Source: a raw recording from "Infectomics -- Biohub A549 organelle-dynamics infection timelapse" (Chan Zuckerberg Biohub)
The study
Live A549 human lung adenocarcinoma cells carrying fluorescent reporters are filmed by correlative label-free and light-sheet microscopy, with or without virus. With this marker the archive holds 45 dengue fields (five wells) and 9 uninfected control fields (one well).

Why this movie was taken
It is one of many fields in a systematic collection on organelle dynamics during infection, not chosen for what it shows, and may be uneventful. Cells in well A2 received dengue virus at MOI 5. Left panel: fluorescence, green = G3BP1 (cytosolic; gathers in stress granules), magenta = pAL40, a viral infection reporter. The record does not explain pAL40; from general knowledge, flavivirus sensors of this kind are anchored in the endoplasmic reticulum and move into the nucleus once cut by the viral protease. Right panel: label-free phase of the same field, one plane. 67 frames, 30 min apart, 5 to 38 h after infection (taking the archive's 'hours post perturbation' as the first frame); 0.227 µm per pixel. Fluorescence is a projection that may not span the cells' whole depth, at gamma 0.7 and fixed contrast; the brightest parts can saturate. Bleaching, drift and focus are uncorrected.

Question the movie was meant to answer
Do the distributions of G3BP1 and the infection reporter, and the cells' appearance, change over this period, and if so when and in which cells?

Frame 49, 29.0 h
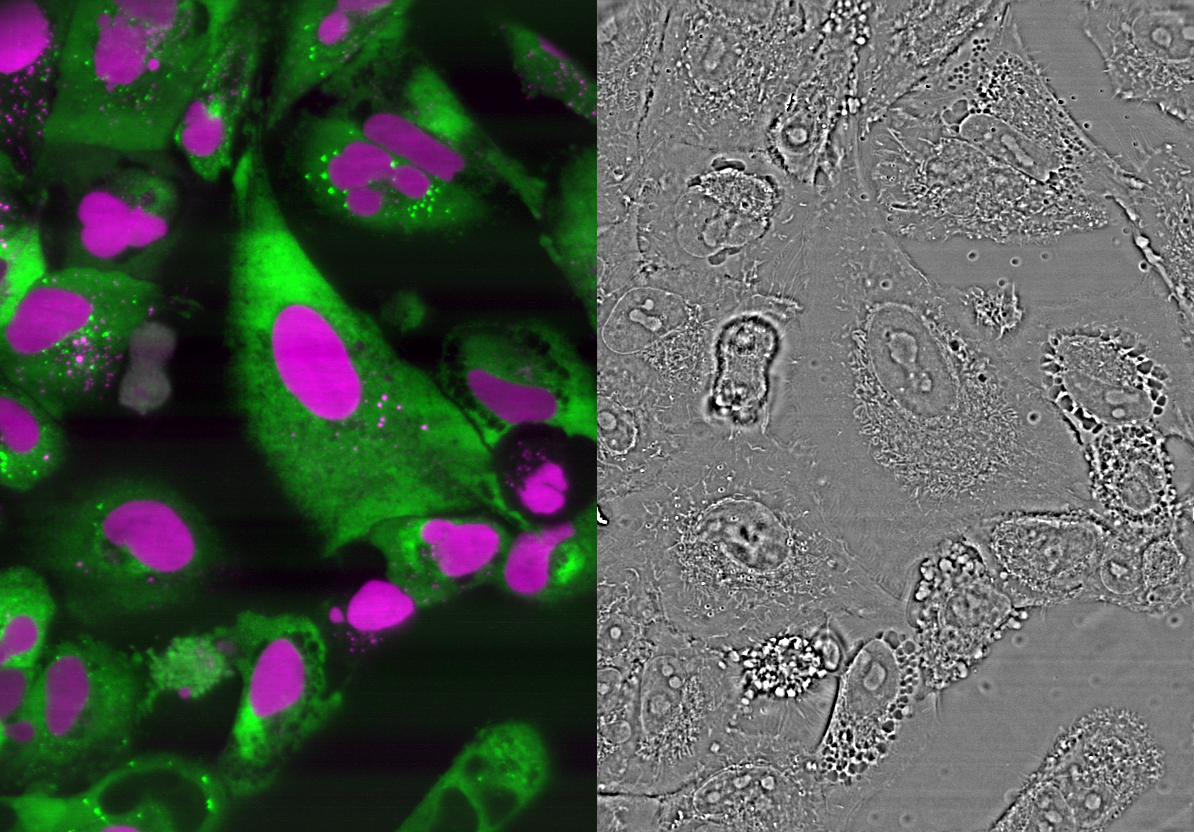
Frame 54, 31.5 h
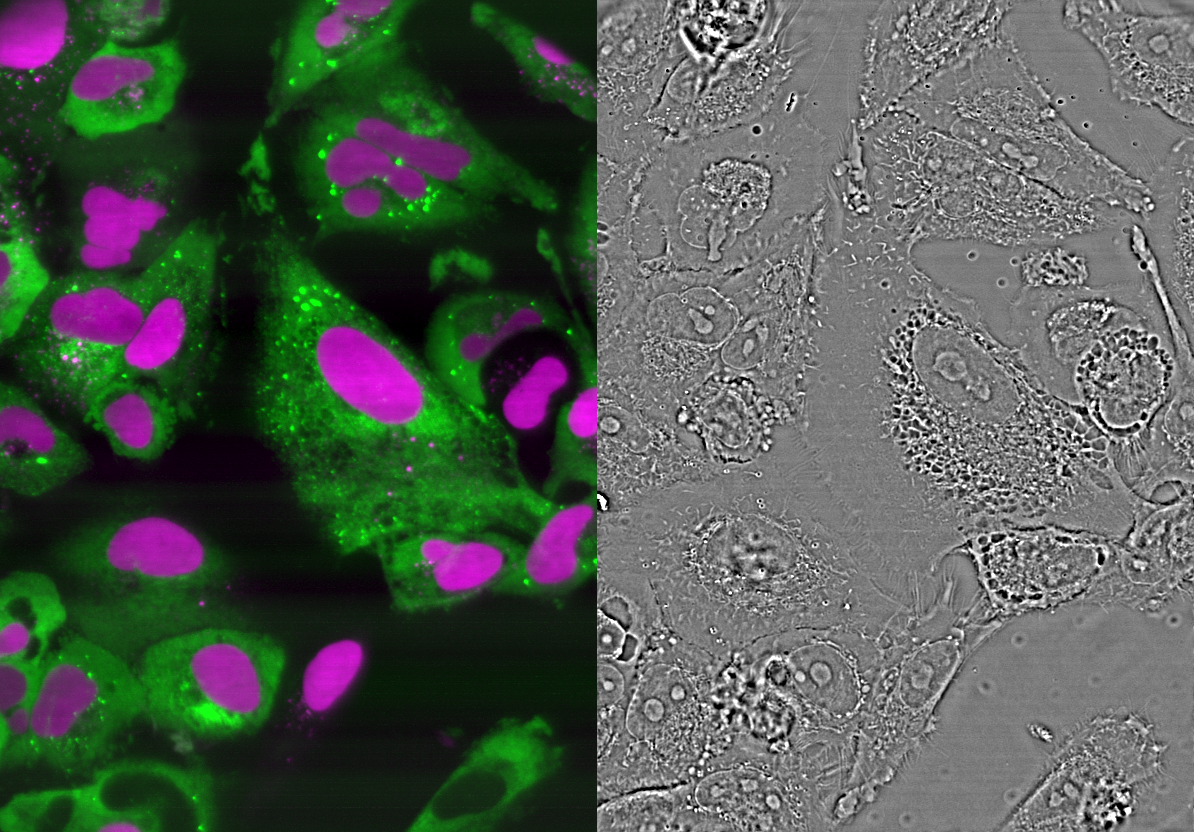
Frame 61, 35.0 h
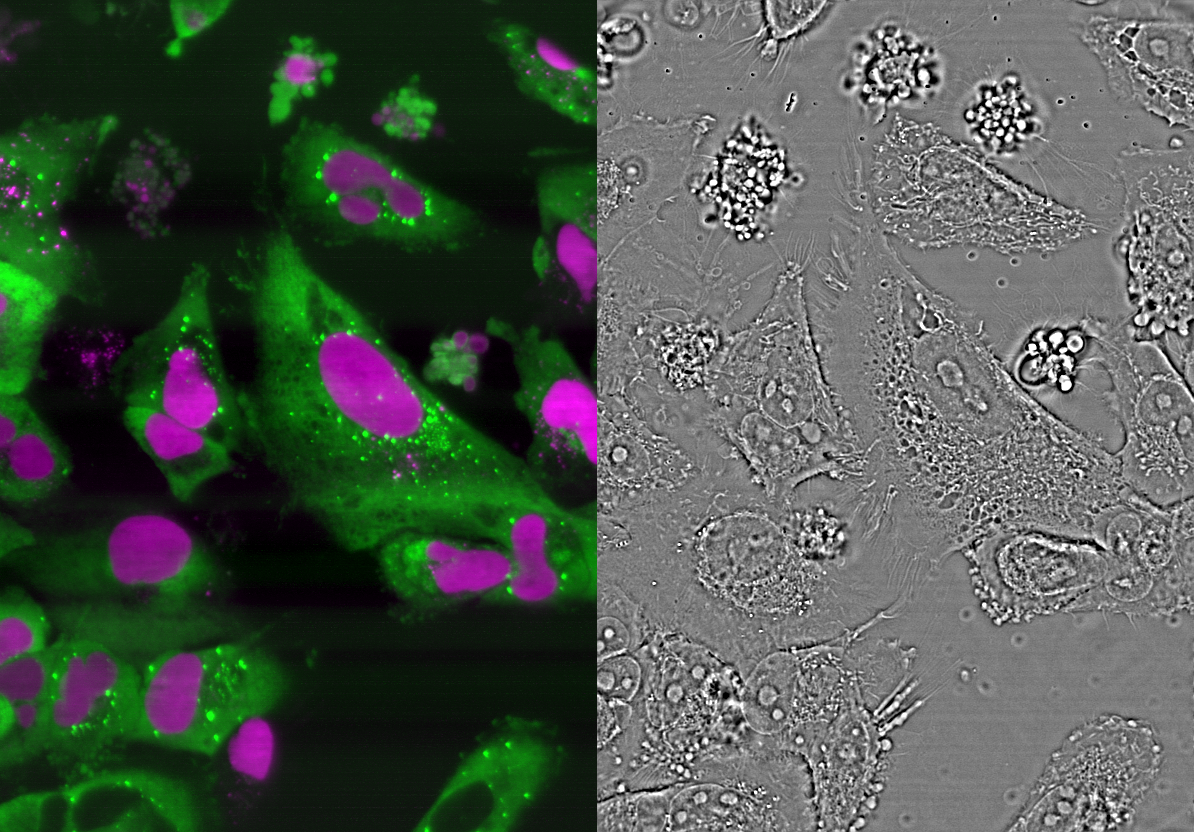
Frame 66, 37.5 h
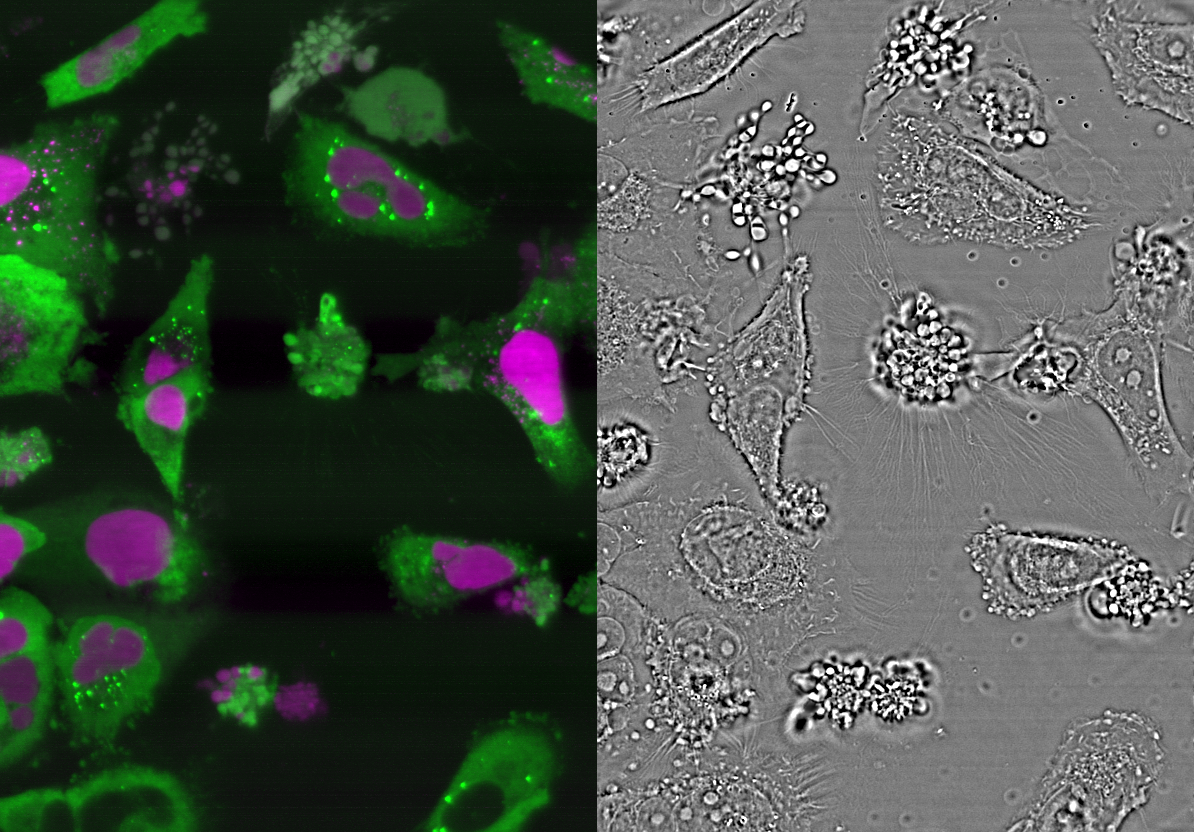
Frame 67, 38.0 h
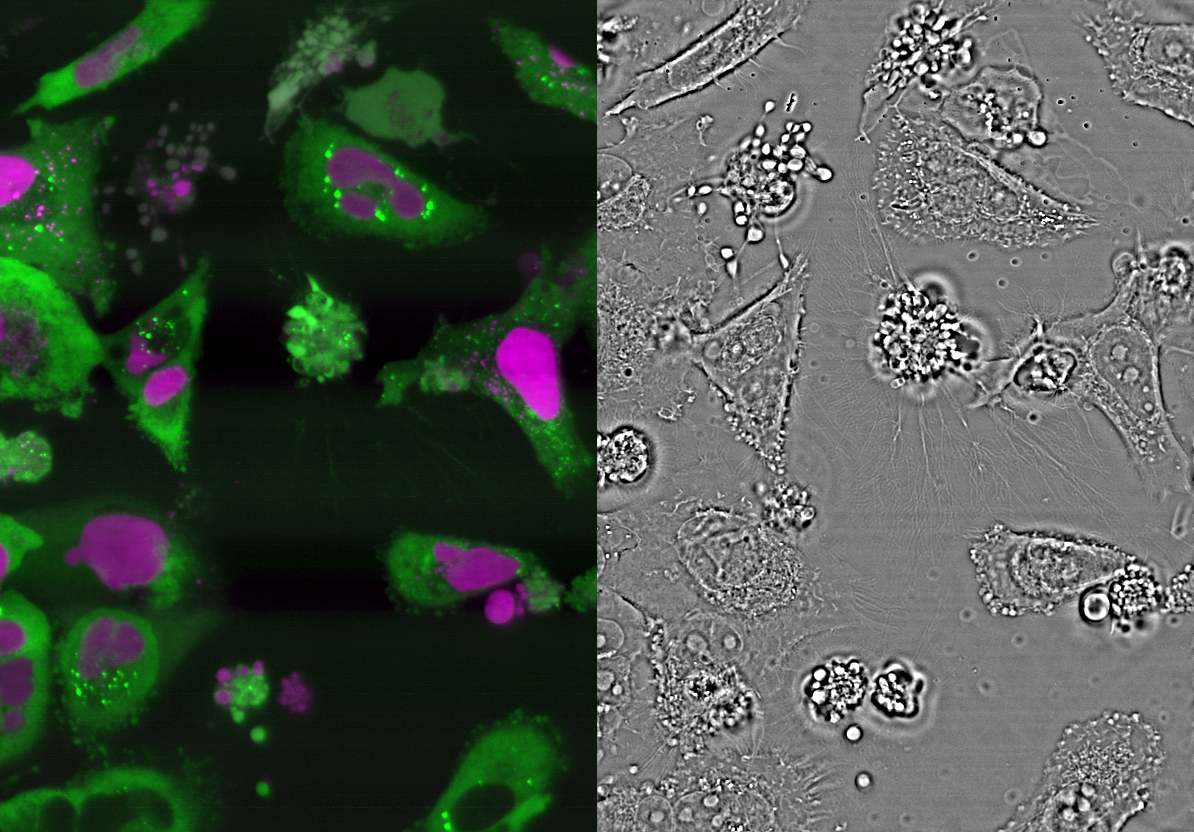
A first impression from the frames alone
Nuclear pAL40 vanishes at blebbing death while G3BP1 stays bright in the corpse. Seen: between 37 and 37.5 h the elongated cell becomes a blebbed ball; its strong nuclear pAL40 is almost gone, yet G3BP1 remains bright in the blebs through 38 h. Simple envelope breakdown should leave a mixed signal, as in the mitotic cell at 28.5-29 h, so dilution alone seems inadequate. The lytic ghost cell at 34-35 h differs: it loses both diffuse signals. Inference: pAL40 may be small enough to leak through limited membrane pores, or be degraded by proteases, while G3BP1 is held by size or in RNA complexes. The selective loss could mark a distinct stage of death.

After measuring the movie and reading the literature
Dying cell's missing infection signal is probably not destroyed
When one infected cell rounded up and died, its nuclear infection signal almost disappeared from the image while another protein stayed bright, but one death cannot show selective loss, and a neighbour's signal that disappeared in the same way was followed within an hour by a bright ball beside it, so limited imaging depth plus ordinary mixing is the more likely cause.

What could not be tested comes first: there are no z-stacks, no membrane dye and no caspase marker, and the movie stops two frames after the death. The cause is therefore inferred. One result is against my reading: reporter relative to G3BP1 ends lower than before death in 5 of 5 deaths where both were measured.

What is seen: at 37.0 h the elongated cell in A2 has a bright reporter-filled nucleus; at 37.5 h it is a green blebbed ball without one. The reporter is not gone. Its projected sum is 6%, then 11%, of its earlier value, spread through the same blebs as G3BP1. G3BP1 keeps its brightness per pixel while its sum falls to 20-23%. A maximum projection of a cell shrinking 6.6-fold in area would do that with no G3BP1 lost, so the fall says nothing about G3BP1 leaving. Even mixing would predict pAL40 of about 0.072 per pixel; the corpse shows 0.028, then 0.053.

Near-total loss in the first corpse frame was seen in 2 of 7 measured deaths, both in A2. In the other one, the neighbour, magenta balls then appeared beside the corpse within an hour, the largest holding about 44% of the earlier nuclear signal, where phase shows a round body. The simplest account is that nuclear material moved back into the imaged depth, though identity rests on position. At 38 h the elongated corpse has an out-of-focus body with neither colour; a second is not clearly dark. That the nucleus sits there is untested.

In 5 of 5 deaths measured in B2, A3 and B1, a magenta nucleus or balls persist at first and reporter then fades or spreads. Their falling ratios would fit leakage, but G3BP1's sum rises in two of them, so these sums are not conserved. A cell that rounds without blebbing also drops from 1,486 to 511 in reporter and 1,468 to 752 in G3BP1 in one frame.

Could the projection have produced it? Yes: the record warns it may miss depth, and its type is unknown. The 30-min interval also hides the transition.

Nearest opened paper: PMC5850402, A549 death after Zika reporter translocation; nuclear leakiness in apoptosis is reviewed in PMC7184752. Nothing new is established. Best reading: missed depth plus mixing, about 60%; mixing alone 17%; selective leakage 15%.

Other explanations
(a) Pure mixing after nuclear envelope breakdown, in view: about 17%. For: at 38 h pAL40 per pixel is within about 27% of the evenly mixed estimate, and G3BP1's sum is what a maximum projection of a contracting cell would give. Against: 61% short at 37.5 h, M/G still 2.1-fold low at 38 h, and the neighbour's ball.
(b) Selective leakage of a small reporter while G3BP1 is held: about 15%. For: M/G ends lower in 5 of 5 deaths with a before-death value: A2 0.35 to 0.17; B2 0.34 to 0.18 (0.31 in the final ghost); B2 0.48 to 0.31 (0.36 in the final ghost); A3 1.5 to 0.63; B1 0.38-0.44 to 0.22. A third B2 death, without a before-death ratio, goes 0.86 to 0.21. Against: the elongated corpse's pAL40 rises 194 to 377; the second B2 death is not monotonic (0.43, 0.59, 0.50, 0.45, 0.31); in the third, G3BP1's sum rises 1,105 to 1,840 as pAL40 falls, and in A3 it rises 1,103 to 1,894, so these sums are not conserved and cannot measure leakage.
(c) Proteolysis or quenching of pAL40: about 5%. Magenta nuclei or balls persist for one or more frames in the 5 other-well deaths.
(d) Bleaching, global focus or exposure change: under 3%. Live neighbours are unchanged.

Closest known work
Nearest: PMC5850402 (opened, passages): A549 cells with a Zika NS2B-NS3 NLS-GFP reporter filmed live; most infected cells die after nuclear translocation, and the nuclear signal can weaken. Same: cell line, reporter type, live death scoring. Differs: Zika; no reporter/cytosol ratio through death in the passages read.
PMC7184752 (opened, passages): review; apoptosis makes the nuclear envelope permeable (caspase-dependent and Bax-dependent), redistributing nuclear proteins. Same: mixing in dying cells. Differs: no flavivirus reporter or blebbed-corpse ratio.
PMC9640912 (opened, passages): dengue ER-anchored NLS reporter, translocation from about 8 h. Same: virus and reporter principle. Differs: no death result in the passages read.
PMC8508646 (not opened; abstract): nuclear collapse in apoptosis. PMC7354628 (not opened; abstract): dengue/Zika protease cleaves nucleoporins.
Left as new: nothing established; only an uncalibrated fall of M/G in 5 deaths.

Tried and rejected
Withdrawn from my first version: that both signals 'mostly left the image' (G3BP1's lower sum follows from area in a maximum projection), and that the mitotic cell sets a 1.6 to 2.4-fold M/G control. Its frame-47 value came from an unsegmented box that can include neighbours; only frames 48 and 49 are used now.
Saturation: none in this nucleus before death. Background change: none. Sums as conserved quantities: rejected, since G3BP1's sum rises in A3 and in the third B2 death.
Limits: hand outlines and fixed thresholds, error not measured. B1 masks (14,000 to 26,000 px) may include adjoining cells. Neighbour boxes differ between frames. Not run: blind census of all deaths, z-stack sums, uninfected deaths.

